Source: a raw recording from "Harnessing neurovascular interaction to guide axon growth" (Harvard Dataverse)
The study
The authors grow microvessels from human brain endothelial cells (hCMEC/D3, unlabelled) and GFP-labelled human brain pericytes in collagen/hyaluronan gels inside microfluidic devices, and test, among other things, their barrier function. No neurons or axons are described in this assay.

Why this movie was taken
It is one of several stage positions from the barrier assay; fields from one device may overlap, and a field need not contain a lumen. Per the file name: low-hyaluronan gel, grown without flow, day 5, perfused at 1 µL/min, thrombin 10 U/mL. Per the paper, 4-kDa FITC-dextran is perfused through the gel, outside the vessels, with thrombin mixed in as a control meant to disrupt the barrier. Grey is 488 nm fluorescence, with GFP (bright cells) and dextran (diffuse) in the same channel; cells or lumens that exclude dye look dark. Single confocal plane, 0.82 µm/pixel, 61 frames, 60 s apart, 0 to 60 min. Time 0 is frame 1; perfusion onset is unrecorded. Fixed contrast, gamma 0.7, smoothed and shrunk; the detector can saturate in part of the field. Not registered, so gel or focus drift can shift cells or take them out of the plane.

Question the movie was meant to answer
How does dextran fluorescence change over time in the gel and within any vessel lumens when thrombin is present?

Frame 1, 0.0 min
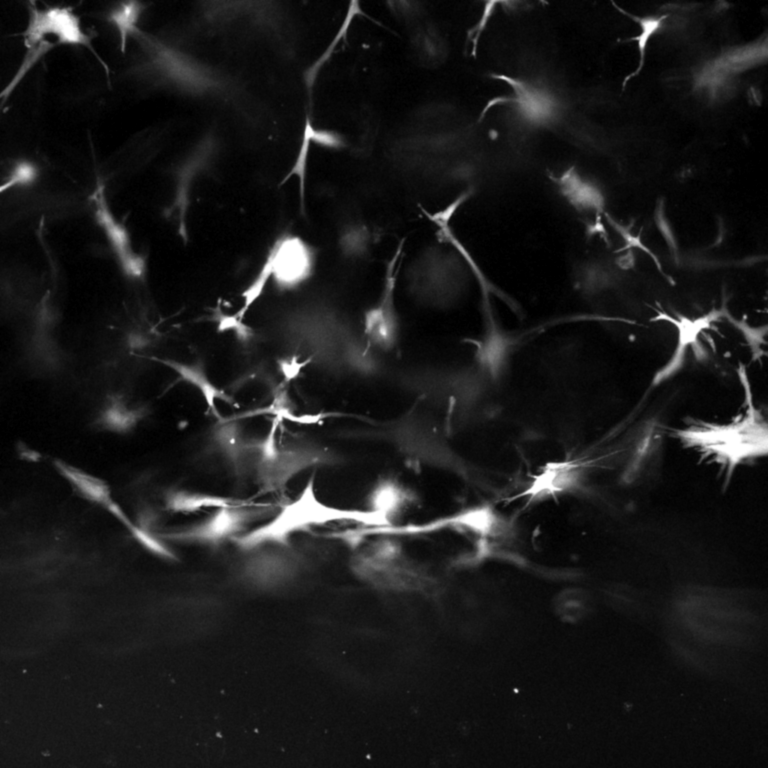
Human brain endothelial cells and pericytes share this collagen/hyaluronan gel, where the endothelium can assemble tubes and pericytes can settle against them. Only the pericytes carry GFP, so the endothelium would show itself indirectly, as lumens or cell bodies that keep dye out. In brain microvessels generally, tight and adherens junctions restrict passage between endothelial cells, and pericytes help maintain that seal. Thrombin cleaves PAR1 on endothelium, and the resulting RhoA-driven actomyosin contraction pulls junctions apart, typically within minutes. The assay asks whether 4-kDa dextran, small enough to spread readily through gel, then enters lumens from outside.

At this moment little dextran appears to have reached the gel: the spaces between pericytes are nearly black. The pericytes are well spread, with branched processes and fine filopodia-like tips suggesting adhesion to the matrix, while a few bodies are rounded. Several elongated pericytes lie end to end along the margin of a cell-poor zone with a faint, even haze. That zone is probably the fluid channel beside the gel, perhaps already holding a little dye, rather than a microvessel. No lumen can be identified with confidence; dark gaps alone could simply be dye-free gel, so barrier state cannot yet be judged.

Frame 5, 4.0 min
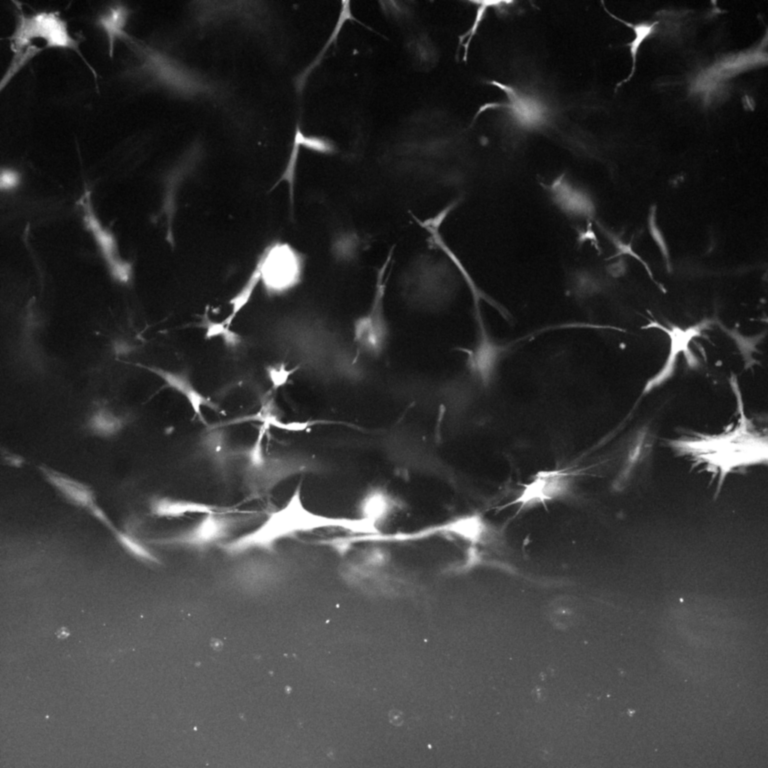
Dextran is now arriving in the channel and beginning to enter the gel. The cell-poor zone brightens steadily from minute to minute, and its small particles differ in every frame while the pericytes beside it stay put, which fits flowing fluid and supports the earlier reading of this zone as the channel. The signal fades from the channel across the line of marginal pericytes, while the deeper gel brightens only slightly. That gradient is what diffusion from a source still filling would produce; cells along the margin might also slow entry, but nothing here shows it.

Thrombin presumably travels with the dye, but at roughly 37 kDa it should spread through gel more slowly, so deeper cells have probably met little of it. The pericytes keep their branches and tips, with no clear retraction; their common displacement is gel or stage drift, not migration. With no definite lumen and little dye deeper in, endothelial leakage still cannot be judged.

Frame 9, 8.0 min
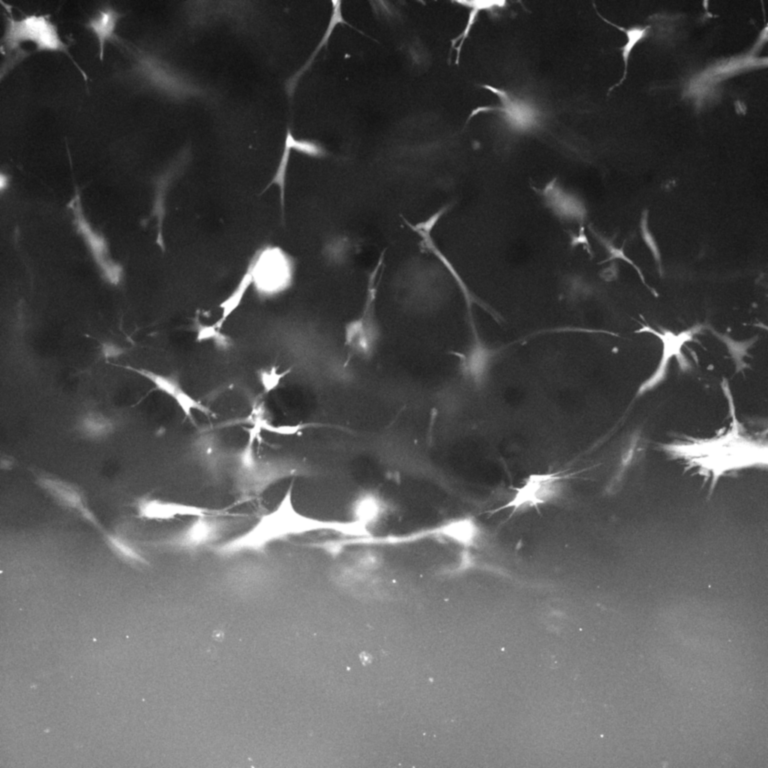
Dextran is now permeating the whole gel, and the regions it cannot enter are beginning to show. The gel brightens steadily, most near the channel, with a shallower rise among the deepest pericytes. For a 4-kDa tracer, diffusion over a few hundred micrometres in minutes is plausible, perhaps helped by flow through the gel.

Rounded dark patches emerge from about 5 to 6 min and keep their places beside the pericytes, including one tucked against the star-shaped pericyte and others just behind the marginal cells. They stand out because the surrounding gel gains dye faster than they do, so they are not simply gel awaiting dye. The smallest could be single unlabelled endothelial cells; the larger ones could be cell clusters or lumens in cross-section, which one plane cannot separate.

None has visibly filled, so thrombin-induced leakage is not yet evident. Pericytes hold their branches and shift together with the gel, without clear contraction.

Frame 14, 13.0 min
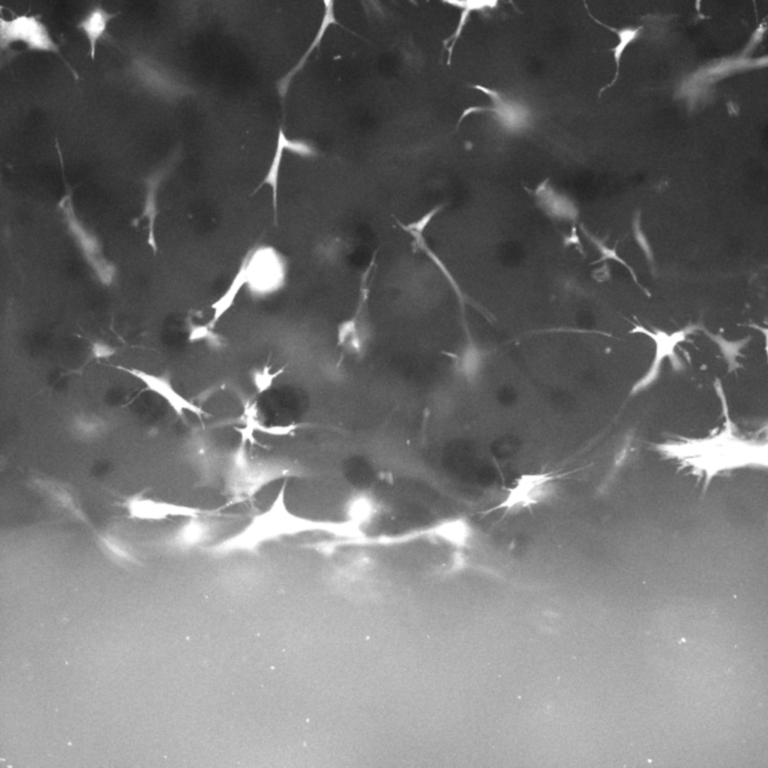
Dextran has now penetrated far enough to reveal dye-excluding structures throughout the gel, not just near the channel. The gel brightens gradually and the gradient persists; round dark spots, about as wide as a pericyte body, sharpen between the deeper pericytes, along with an elongated dark patch behind one of them. These sites probably became visible as dye surrounded them, rather than forming now.

The larger patch beside the star-shaped pericyte looks lobed, which favours a cluster of unlabelled endothelial cells, though a lumen remains possible. Free 4-kDa dextran should equilibrate across such a small space in seconds, so minutes of darkness imply a real barrier. Intact plasma membranes would suffice, so only a proven lumen would make this evidence of tight junctions.

No patch fills abruptly, and the pericytes drift together without retracting. Thrombin disruption therefore remains undemonstrated, even near the channel, where exposure should be earliest.

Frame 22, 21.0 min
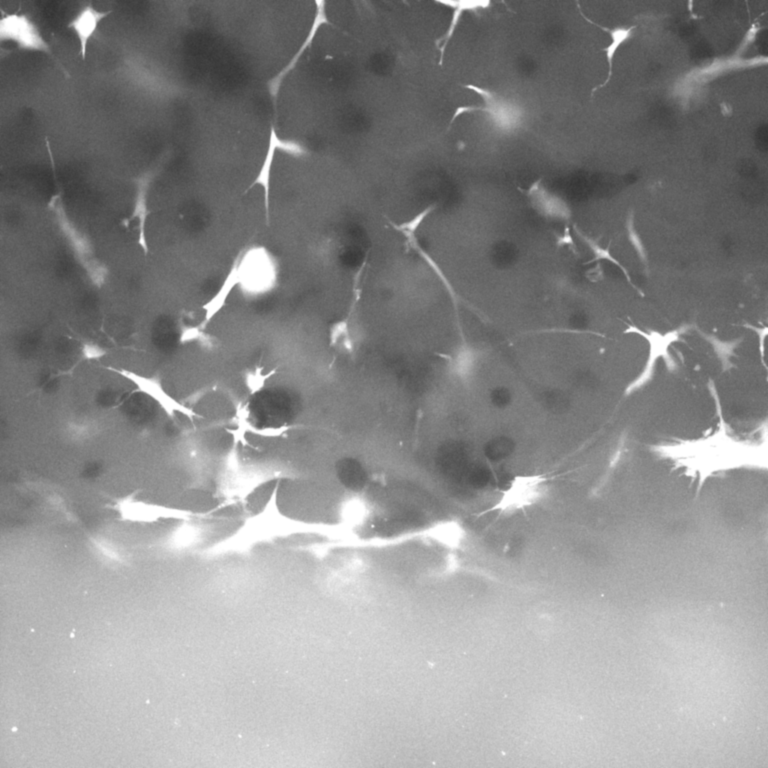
Dextran keeps loading the gel, and the dye-excluding cells and structures hold out against it. The deep gel roughly doubles in signal while the channel gains about a fifth, so the gradient is relaxing as diffusion catches up with a source that is itself still rising.

More dark spots now stand out among the deepest pericytes, probably unlabelled endothelial cells or small clusters revealed as dye surrounds them. The elongated patch behind one deep pericyte gains contrast and is the most tube-like shape here, but it could be an endothelial cord without a lumen. The lobed patch beside the star-shaped pericyte and those behind the margin lighten by about half, yet only in step with the gel, staying near 55 to 65% of its signal. Light from dye above and below the plane would rise in just that proportion, whereas leakage should close the gap.

Thrombin has presumably reached the marginal cells by now, but pericytes there keep their spikes and branches. Faint processes fade at the channel edge, probably masked by dye rather than retracted, and the shared sideways shift is drift. Endothelial barrier failure remains unshown.

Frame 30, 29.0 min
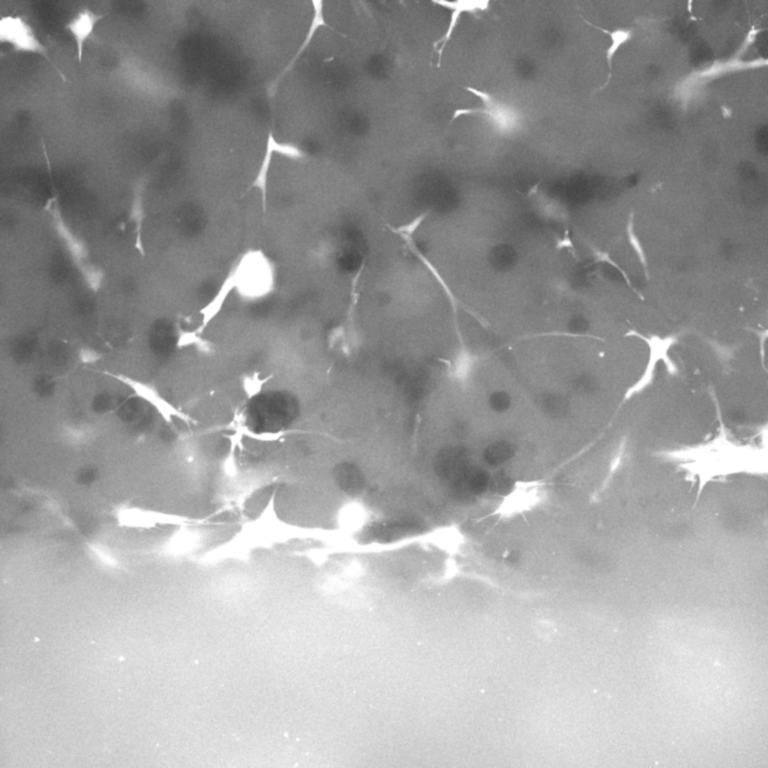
Dextran continues to load the gel, while most dye-excluding structures still hold out against it. The deep gel gains proportionally more than the channel, so the gradient keeps relaxing without any sudden step.

The patch beside the star-shaped pericyte now resolves into several tightly packed, rounded lobes, as does the group behind the marginal pericytes. That strengthens the case for clusters of unlabelled cells, probably endothelial, over open lumens. Their plasma membranes alone would exclude dextran, so their persistence says little about tight junctions.

One single-cell-sized patch behind the margin does lose contrast gradually. A dying cell admitting dye could look like this, but focus drift is likelier: some pericyte processes blur while others sharpen, including one linking the branched pericyte to its spiky marginal neighbour, and a dark strip emerges beside the marginal cells. For the same reason, fading pericyte tips are not evidence of thrombin-driven retraction. With no confirmed lumen filling, endothelial barrier failure remains undemonstrated.

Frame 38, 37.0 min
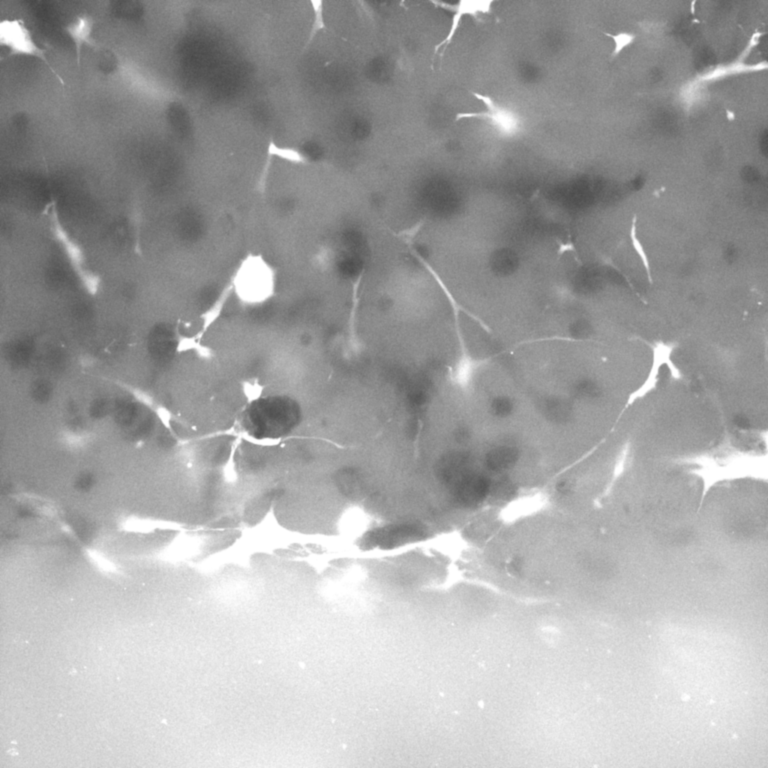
Dextran is still loading the gel, but the dye-excluding structures mostly keep their contrast, so no compartment shows the filling expected of a leaking lumen. The gel brightens smoothly right up to the deepest pericytes, as continued diffusion would produce.

The patch beside the star-shaped pericyte stays at about half the signal of the gel and now shows lighter streaks between its lobes. Dye between packed cells would look like this, but a faint GFP-positive thread already lay over this patch at 0 min, before dye arrived. Pericyte processes are therefore at least as likely, and the streaks do not settle cluster against lumen. The dark strip beside the marginal pericytes sharpens into an elongated oval, possibly a cord or short tube cut obliquely, but with no visible wall or filling.

The single-cell-sized patch behind the margin fades gradually almost to gel level while keeping a faint outline. Membrane failure in one cell remains possible, but so does its slipping out of the plane.

The spiky marginal pericyte looks smoother, yet processes of the star-shaped pericyte sharpen as others vanish. That mix suggests focus drift rather than general thrombin-driven retraction.

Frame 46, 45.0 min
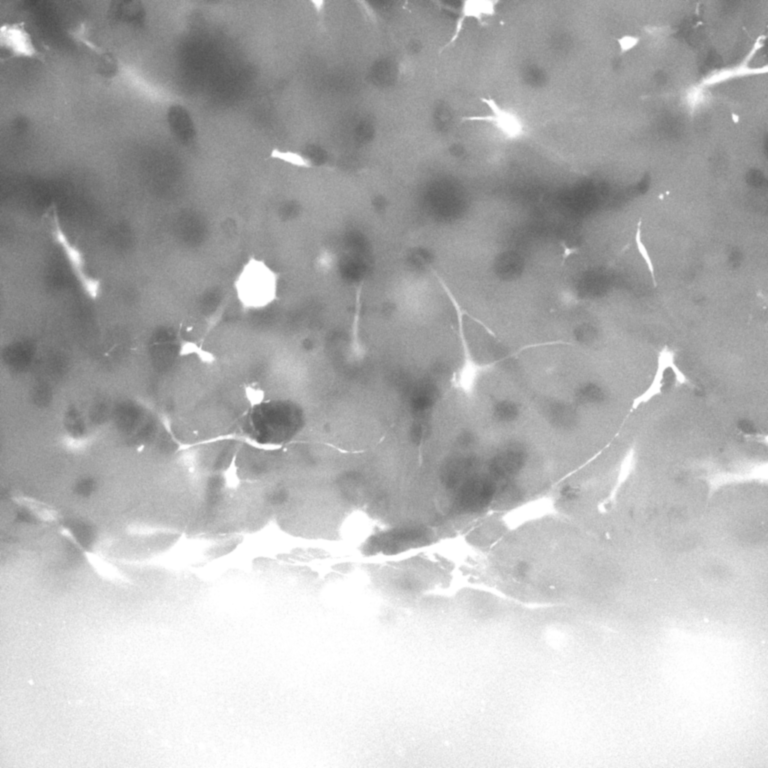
Dextran signal picks up pace, while the dye-excluding cells and clusters still hold out against it. From about 39 min the channel and even the deepest gel brighten faster at the same moment, the deep gel gaining nearly a fifth over these eight minutes. Diffusion from the channel should reach deep gel with a lag, so a shared change in illumination or detection is likelier than diffusion alone, with a wider change in dye supply also possible. The channel ends close to detector saturation.

The lobed patch beside the star-shaped pericyte stays dark, and fine threads, probably GFP-positive processes, show more clearly along its flank. That pericyte may grip the cluster, the kind of contact pericytes make with endothelium, although the cluster's identity is unproven. The group behind the margin and the oval beside the marginal pericytes also persist without filling.

The star-shaped pericyte's hub dims and loses its visible link to the swollen end of its lower arm, while that end stays put and the cell's long side process sharpens toward its tip. The rounded pericyte's link to its small neighbour likewise fades in place. Continued focus drift explains this mix better than RhoA-driven contraction, so thrombin's effect on cells or barrier remains unshown.

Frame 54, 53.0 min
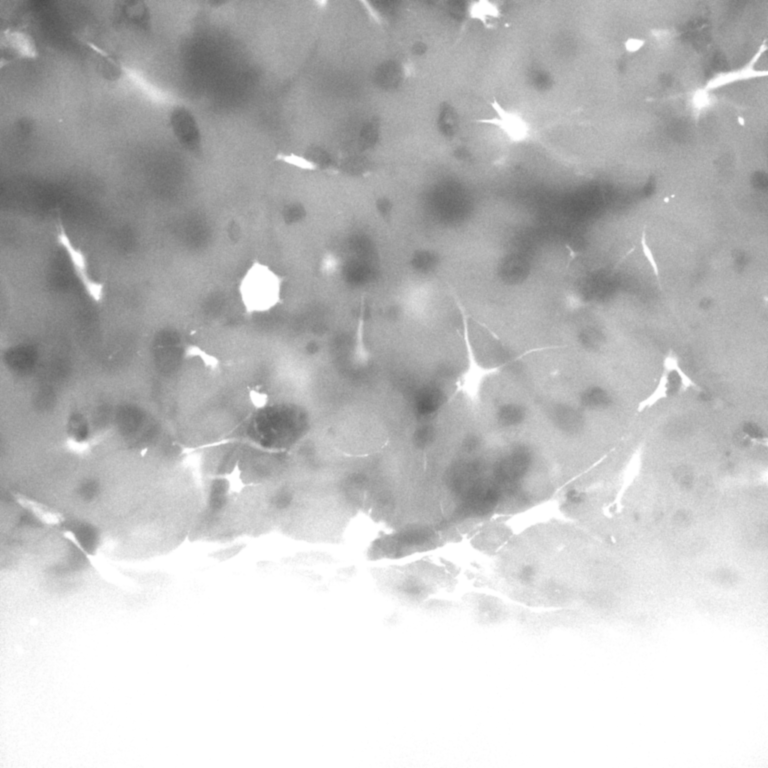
Dextran is still accumulating in the gel, its gain slowing again after about 47 min, and the dye-excluding clusters have not filled. The channel saturates the detector over this interval, so its brightness no longer tracks source concentration. Near the channel, small dark spots now stand out just beyond the marginal pericytes, probably unlabelled cells at the gel edge coming into focus against bright dye.

The lobed cluster beside the star-shaped pericyte stays at about half the gel's signal, and beaded threads now cross its face. They are dimmer than the surrounding gel, so brightness alone cannot separate GFP from dye between cells, but their beaded, branching form and a thread seen there before dye arrived favour pericyte processes. The oval along the margin and the group behind it lighten only about as much as the surrounding gel, with no sudden entry of dye.

The long process passing that cluster loses its middle, while its curved far end stays in place. A retracting process would pull its tip inward, so this one is probably tilting out of the plane. The swollen end of the star-shaped pericyte's former lower arm now appears as a separate, spiky body as the hub above it fades; it has not moved, which again suits a changing plane. After nearly an hour, thrombin-driven contraction or barrier failure remains undemonstrated, and without a proven lumen this field cannot rule it out.

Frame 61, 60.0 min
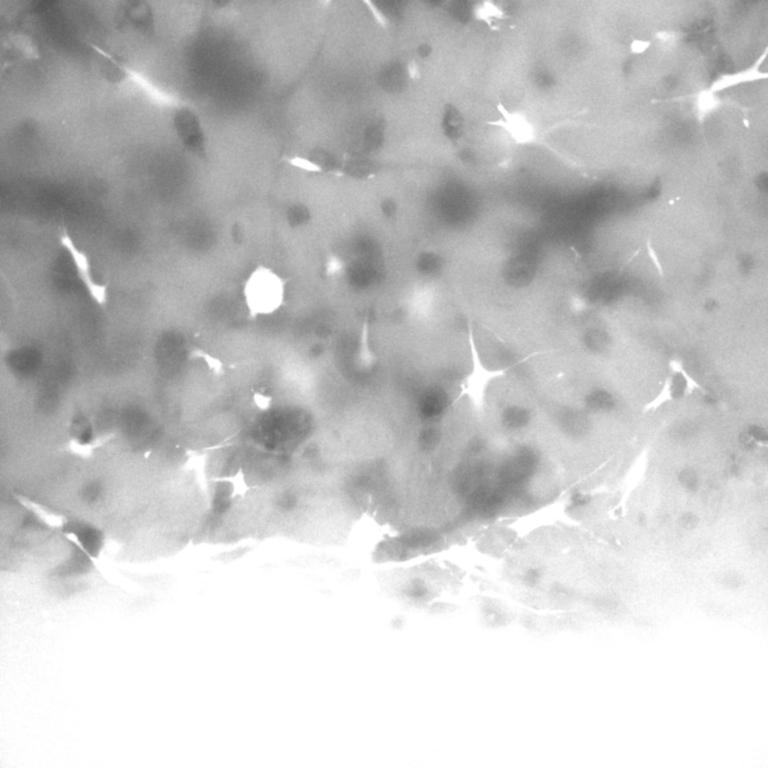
Over the final minutes dextran enters the gel only slowly, and the dye-excluding cells and clusters still keep it out. The gel lightens slightly, while the saturated channel hides any remaining rise at the source. More small dark spots emerge at the gel edge, probably unlabelled cells entering the plane. The lobed cluster stays dark though blurrier. The elongated patch first seen behind a deep pericyte at 13 min now forms part of a broad, blurred, branching region and is among the darkest places in the gel. That region could be a cord or vessel lying off the plane, but it shows no wall or filling. The single-cell-sized patch that had faded behind the margin has regained a little contrast since 45 min, which suits movement relative to the plane better than a dead cell full of dye.

One deep pericyte's upward process and a marginal pericyte's long process lose their outer ends, which alone could suggest retraction. However, the curved process beyond the lobed cluster fades in place, the cluster's beaded threads dim, and another deep pericyte's branches sharpen, so focus drift remains likelier.

Across the hour, dextran loaded the gel progressively without visibly filling any excluded structure. With no confirmed lumen, this field shows dye transport and exclusion, but neither preserved nor thrombin-disrupted endothelial barrier.

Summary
Brain endothelial cells and GFP-labelled pericytes share this gel, and dextran spreading from the neighbouring channel reveals whatever excludes it. At 0 min the gel is nearly dye-free and only the spread, branched pericytes stand out. By 4 min dextran is filling the channel, and by 8 min it has entered the gel, leaving a gradient away from the margin. Dye-excluding bodies appear from about 5 to 6 min and are numerous by 13 to 21 min as dextran surrounds them. Most are probably unlabelled endothelial cells or clusters. Gel loading slows towards 37 min, quickens from about 39 to 47 min, then slows again while the channel saturates the detector. Most excluding structures stay darker than the gel. One cell-sized patch fades by 37 min but regains a little contrast by 60 min, favouring movement relative to the plane over membrane failure. Thrombin would be expected to contract endothelium through PAR1 and RhoA. Some pericyte processes disappear in place while others sharpen, so focus drift is likelier than general retraction.

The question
The movie answers this partly. Dextran fluorescence in the gel rises progressively, earliest near the channel and then among the deepest pericytes; by 29 min the gel just behind the margin has made about 70% of its hour-long gain and the deepest gel just over half. The quickening near 39 to 47 min appears at once in channel and deep gel, and in two other fields of the same thrombin condition, so a shared change in imaging or dye supply is likelier than a cell response. Display gamma, smoothing and late channel saturation limit these figures. The lumen part is not answered: no lumen is confirmed, and structures that stay dark at 60 min could exclude dye by plasma membranes alone. The lobed cluster and the group behind the margin stay near 50 to 65% of the gel's signal from 13 min onward. Neither leakage nor a preserved endothelial barrier can be claimed. No effect can be assigned to thrombin: thrombin-free fields from other devices also keep dark bodies for about an hour, so their persistence does not report on it. Even a leaking lumen would need such a control, because hCMEC/D3 monolayers are only moderately restrictive [PMC7449095].

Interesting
1. Pericytes repeatedly lie against dye-excluding bodies. A faint thread crosses the lobed cluster before dye arrives, beaded threads are clear by 45 to 53 min, and from about 37 min one branched pericyte's arms appear to enclose a dark body. A thrombin-free field shows a pericyte draped over a dark body too, so this is probably not a thrombin response. It could be early pericyte recruitment to endothelium. Close apposition is fairly sure, but contact and partner identity are not. Z-stacks with CD31 and basement-membrane staining would test it. It could matter for the assay: in rat cells over 24 h, 1 to 3 U/mL thrombin raised permeability only when pericytes were present [PMC5425209].

2. Pericytes line the gel margin end to end throughout. They may prefer the interface for its stiffness, nutrients or attachment surface, or may have been placed there by loading. The arrangement is clear, its cause a guess. Imaging from seeding, with varied gel stiffness and medium supply, would separate these.

3. An elongated dark patch among the deep pericytes, visible from 8 to 13 min, appears by 45 min as part of a broad, branching dark region and only darkens relative to the gel, while many excluding bodies remain separate. Endothelial assembly may be incomplete, with a cord or vessel off the plane. Confidence is low. Z-stacks with an endothelial stain and a different-colour dye perfused into any lumen would show whether it is hollow and connected.

